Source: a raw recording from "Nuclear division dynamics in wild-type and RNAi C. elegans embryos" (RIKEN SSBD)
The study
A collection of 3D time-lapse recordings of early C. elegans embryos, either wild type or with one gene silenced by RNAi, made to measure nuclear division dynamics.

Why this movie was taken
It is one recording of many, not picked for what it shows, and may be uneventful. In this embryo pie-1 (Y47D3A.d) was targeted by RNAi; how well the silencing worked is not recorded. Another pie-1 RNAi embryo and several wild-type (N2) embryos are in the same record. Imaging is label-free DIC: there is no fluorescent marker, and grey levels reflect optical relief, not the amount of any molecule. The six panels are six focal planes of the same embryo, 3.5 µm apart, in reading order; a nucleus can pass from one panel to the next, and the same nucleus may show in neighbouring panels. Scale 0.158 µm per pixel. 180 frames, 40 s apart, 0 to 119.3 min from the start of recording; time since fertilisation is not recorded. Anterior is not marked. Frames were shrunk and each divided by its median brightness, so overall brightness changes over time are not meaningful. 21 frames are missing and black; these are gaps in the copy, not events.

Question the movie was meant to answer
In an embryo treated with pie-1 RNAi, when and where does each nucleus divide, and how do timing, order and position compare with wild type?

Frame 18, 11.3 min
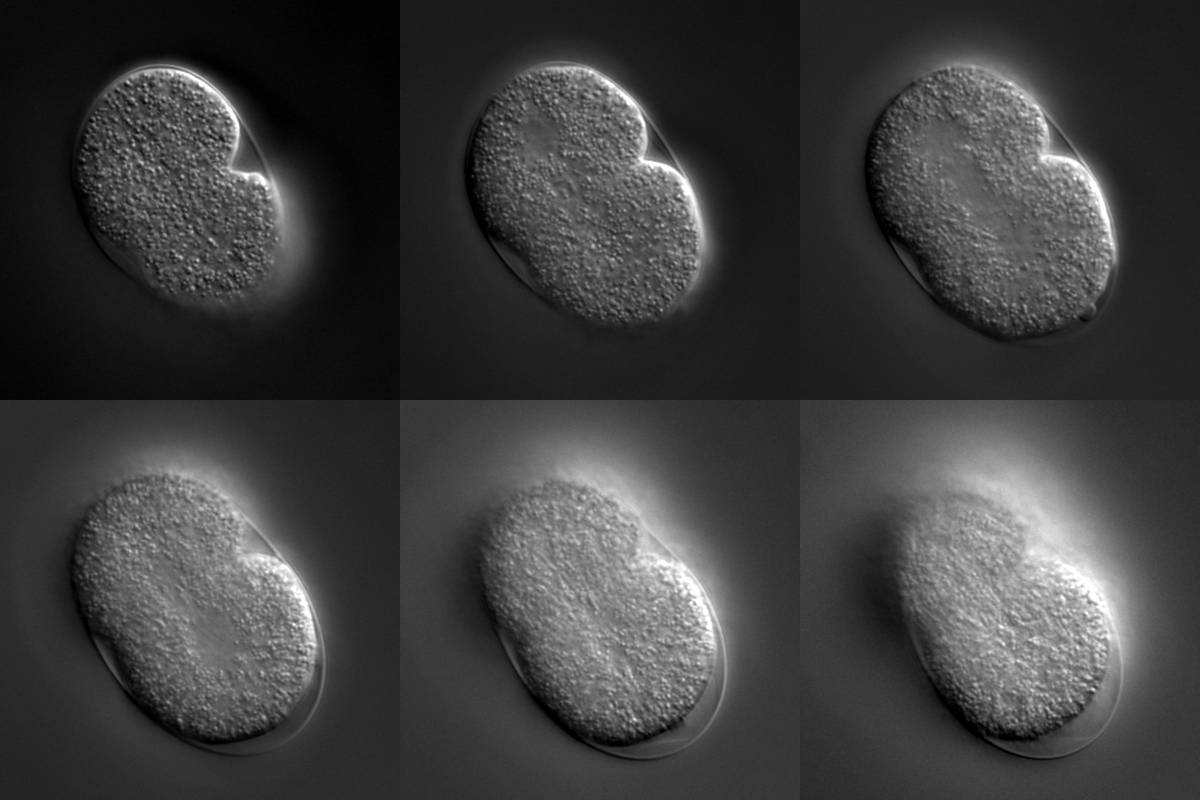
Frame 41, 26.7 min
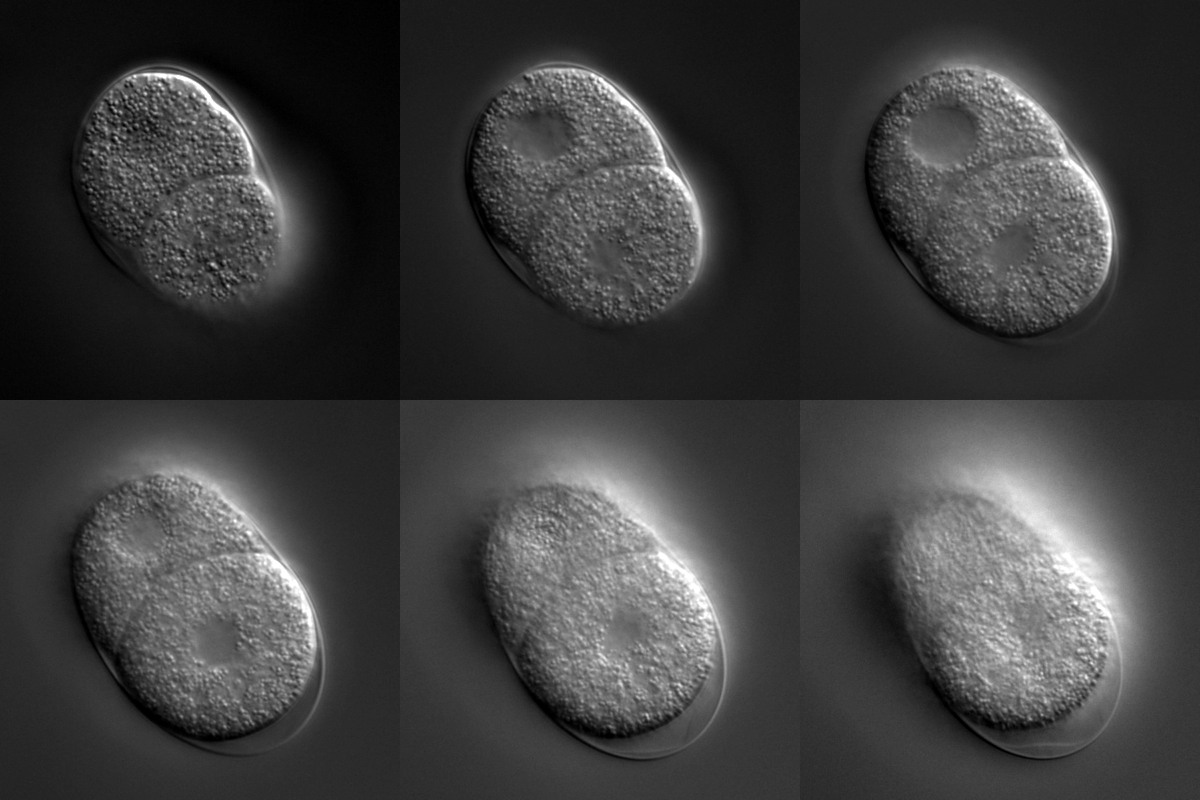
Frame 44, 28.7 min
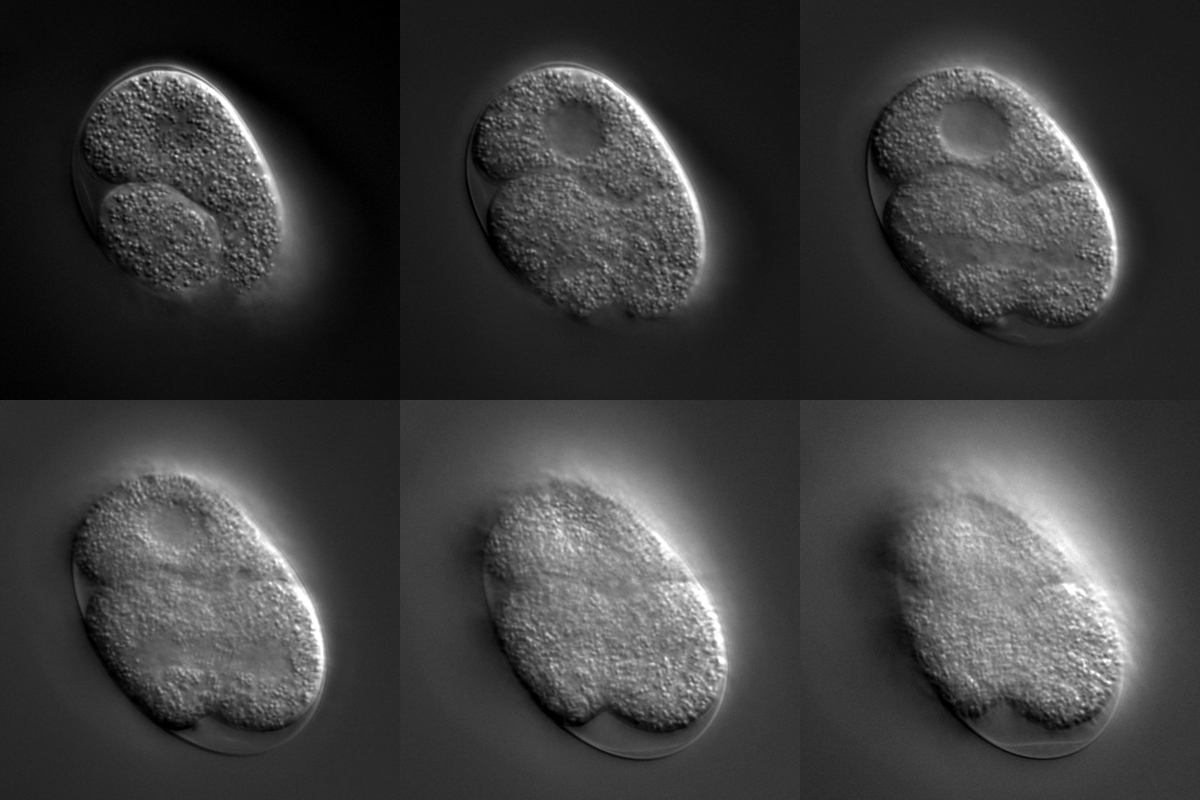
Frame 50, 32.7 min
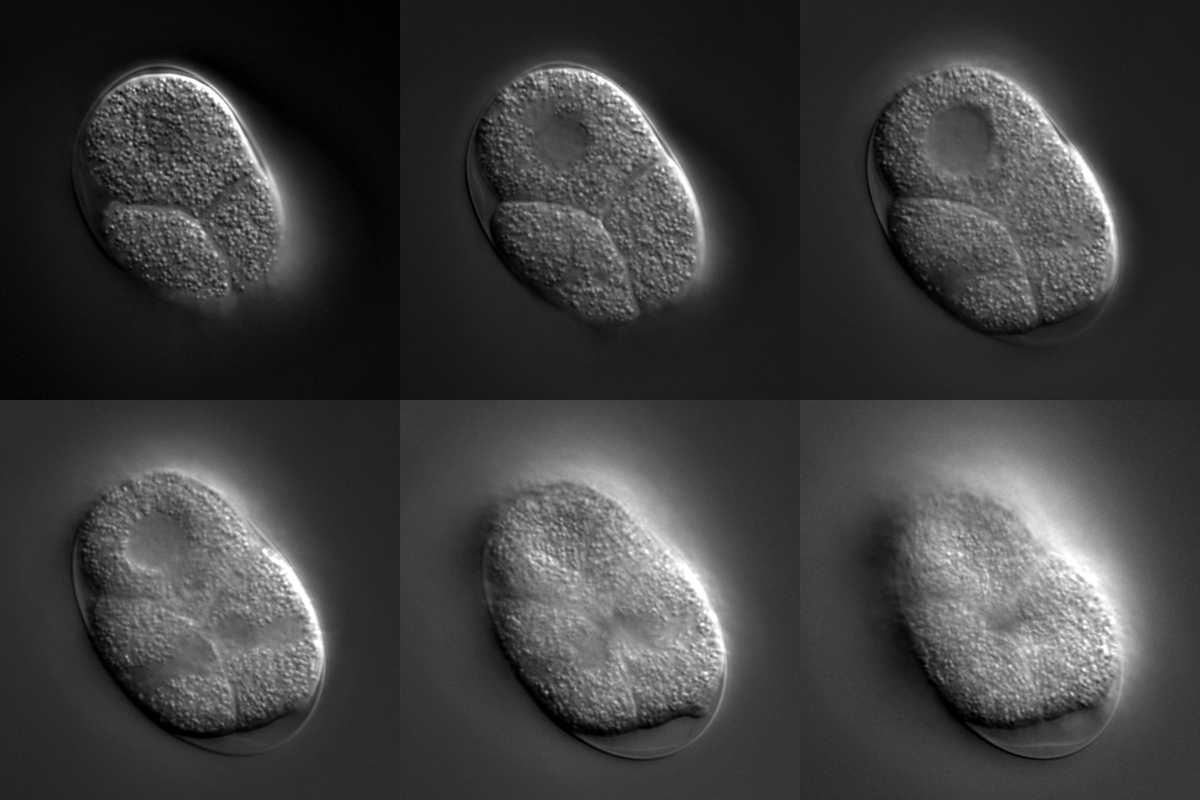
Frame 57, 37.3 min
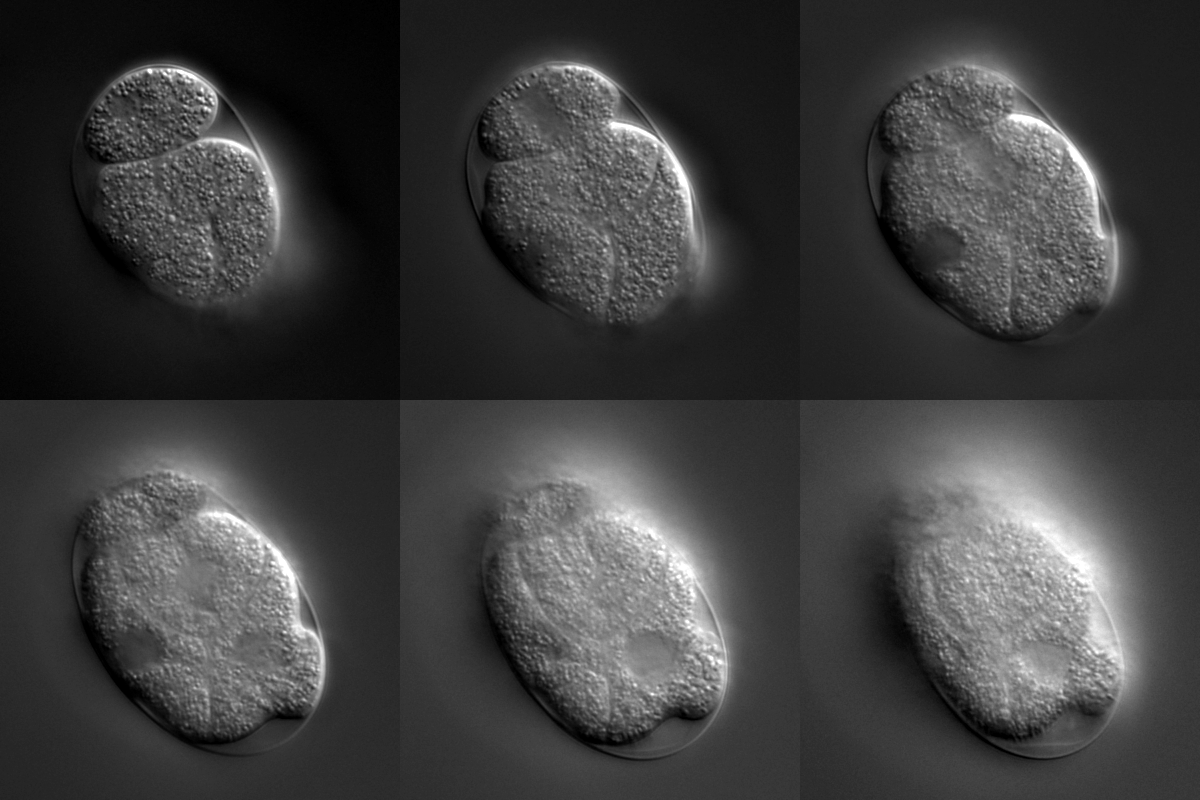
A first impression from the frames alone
Mitosis runs at an ordinary pace while interphase carries the slowing. Seen: the zygote loses its pronuclear outlines at about 8-9.3 min and furrows just after 10 min. AB's nucleus is ragged at 26.7 min and AB cleaves by 28.7. P1 fades at 34-34.7 and furrows by 36. ABa loses its nucleus at about 49-50 and furrows by 52.7. Each interval is only about 2-3 min, within the usual few minutes for C. elegans blastomeres, although AB to ABa took 24 min against 13 in N2. Pronuclear meeting to breakdown, about 6 min, also looks ordinary. Inference: cooling should stretch mitosis and interphase together, so the cause probably acts on S phase or on mitotic entry. This is a stronger argument against temperature than the uneven lags in my summary. Limits: 40 s sampling, missing frames and DIC-based calls of breakdown.

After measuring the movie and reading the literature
Slow embryo: long interphases, normal-length entry into division
In one slow-developing worm embryo, all five cells that could be timed waited 1.3 to 1.9 times as long as normal before dividing, yet once a nucleus broke down the cell began to cleave within about one movie frame of the normal time.

What decides the cause cannot be tested here: there is no S-phase or checkpoint marker, no temperature record, no control-RNAi embryo, and only one slow embryo. And one test I could run for my preferred cause failed (below).

A worm blastomere alternates DNA replication and division with almost no gap, so which half is long tells much about why an embryo is slow. The first reader saw that in this slow pie-1 RNAi embryo nuclear breakdown to furrow is ordinary while interphase is long, and argued against cold.

The observation holds. I timed breakdown, spindle elongation, furrow and nuclear return in this embryo, its sibling and N2 embryos. Breakdown to furrow lies within or below the N2 range in 4 of 6 cells and is 0.5-1.5 frames longer in 2 of 6 (ABa, P2), about 1.1-fold in sum. AB's spindle zone lengthened at least as fast as in N2. Interphase was longer in 5 of 5 cells: AB 1.3-fold, P1 1.77, ABa 1.8, EMS 1.9, P2 1.86. One correction: division is ordinary only up to the furrow. Nuclei re-form late, 1.2-fold by automated measure and up to two-fold by eye.

The interpretation is partly supported. Its premise that cooling stretches both phases alike is weak: in frog extract they scale differently. A better argument is that the AB-P1 lag is 8 min instead of 2, while AB itself passes through mitosis at normal speed, so one global clock rate does not fit. Replication stress is known to delay P1 more than AB and AB's daughters more than AB (PMC5058509), and both rankings appear here. But that paper also finds the P cell always delayed most in its round, and here P2 is not delayed more than EMS. Two of three predictions hold, so I put slow or checkpointed S phase at about 45%, with general damage about 20% and cold about 15%.

A link to pie-1 is poorly supported: the pattern is marked in 1 of 2 RNAi embryos, the other being 1.1- to 1.2-fold slow. No source paper is linked and searches found none.

Projection over planes and black frames can shift a breakdown call by about a frame, but not create interphase delays of 5 to 21 frames. What is new is a single embryo showing a known kind of delay. Useful next: checkpoint-deficient (atl-1/chk-1) background with PCNA and histone markers at measured temperature; loss of the excess AB-P1 lag would support a replication checkpoint.

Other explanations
1. General sickness: light damage, low oxygen, compression (about 20%). For: slowing grows over time (about 1.3, 1.8, 2.0) and is near-uniform at the 4-cell stage. Against: AB spindle elongation is normal. Light damage would merge with the best explanation through DNA damage.

2. Cooler specimen (about 15%). For: slows everything; temperature is not recorded (a related group recorded at 22 °C, PMC1175842). The reader's premise that cooling stretches both phases together is unsafe: in frog extract interphase-through-metaphase and mitotic exit scale differently with temperature (PMC12394406), and late nuclear re-formation here would fit a broader slowing. Against: does not predict a four-fold AB-P1 lag with normal-speed AB mitosis.

3. Sampling and unblinded scoring hide a real M-phase stretch (about 13%). For: ABa and P2 are 0.5-1.5 frames longer than N2, so a 1.3-1.5x stretch in those two cells is possible. Against: a 1.75x stretch predicts 6-7 frames in AB and P1 and ~5.7 in EMS; 4, 3.5 and 3 were seen.

4. pie-1-specific effect (about 5%). Against: sibling nearly normal; AB, expected from known biology to inherit little PIE-1, is also slow.

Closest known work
Nearest: PMC5058509 (opened). Same: interphase timed from ingression to nuclear envelope breakdown in early C. elegans DIC; replication stress lengthens it unequally, P1 more than AB and ABa/ABp more than AB. Differs: stress was applied (HU, UV-C); P cells are delayed most in each round, which fails here for P2 vs EMS; the passages read do not time breakdown to furrow or mention pie-1. Left as new: only a single untreated-by-drug example with M-phase timing beside it.
PMC4521082 (opened at passages): replication faults delay breakdown or slow decondensation; differs in gene depletions and fluorescent markers.
PMC12394406 (opened): interphase and M-phase scale differently with temperature, in frog extract; no worm phase-by-phase data in the passages read.
PMC1175842 (opened at passages): same kind of recording and texture-based detection; not about delay.
Brauchle 2003 and Encalada 2000 are cited in these papers as showing P1 more delayed than AB; not opened.

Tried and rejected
First automatic segmentation over six planes merged nuclei with the embryo edge; limiting to planes 2-5 and renormalising worked, checked by eye against visible nuclei. A first impression of two-fold longer telophase was not kept as a number: automated roundness gives ~1.2x. Small egg size rejected as cause. M-phase in ABa's daughters could not be scored, nuclei being flattened at the surface. Test of "P cell delayed most" at the four-cell stage: negative. EMS and P2 in the sibling and two other N2 embryos, and ABa in one N2, were to be scored but a check could show no pictures, so they stay unscored. Searches for a pie-1 timing defect found nothing relevant in titles and abstracts.

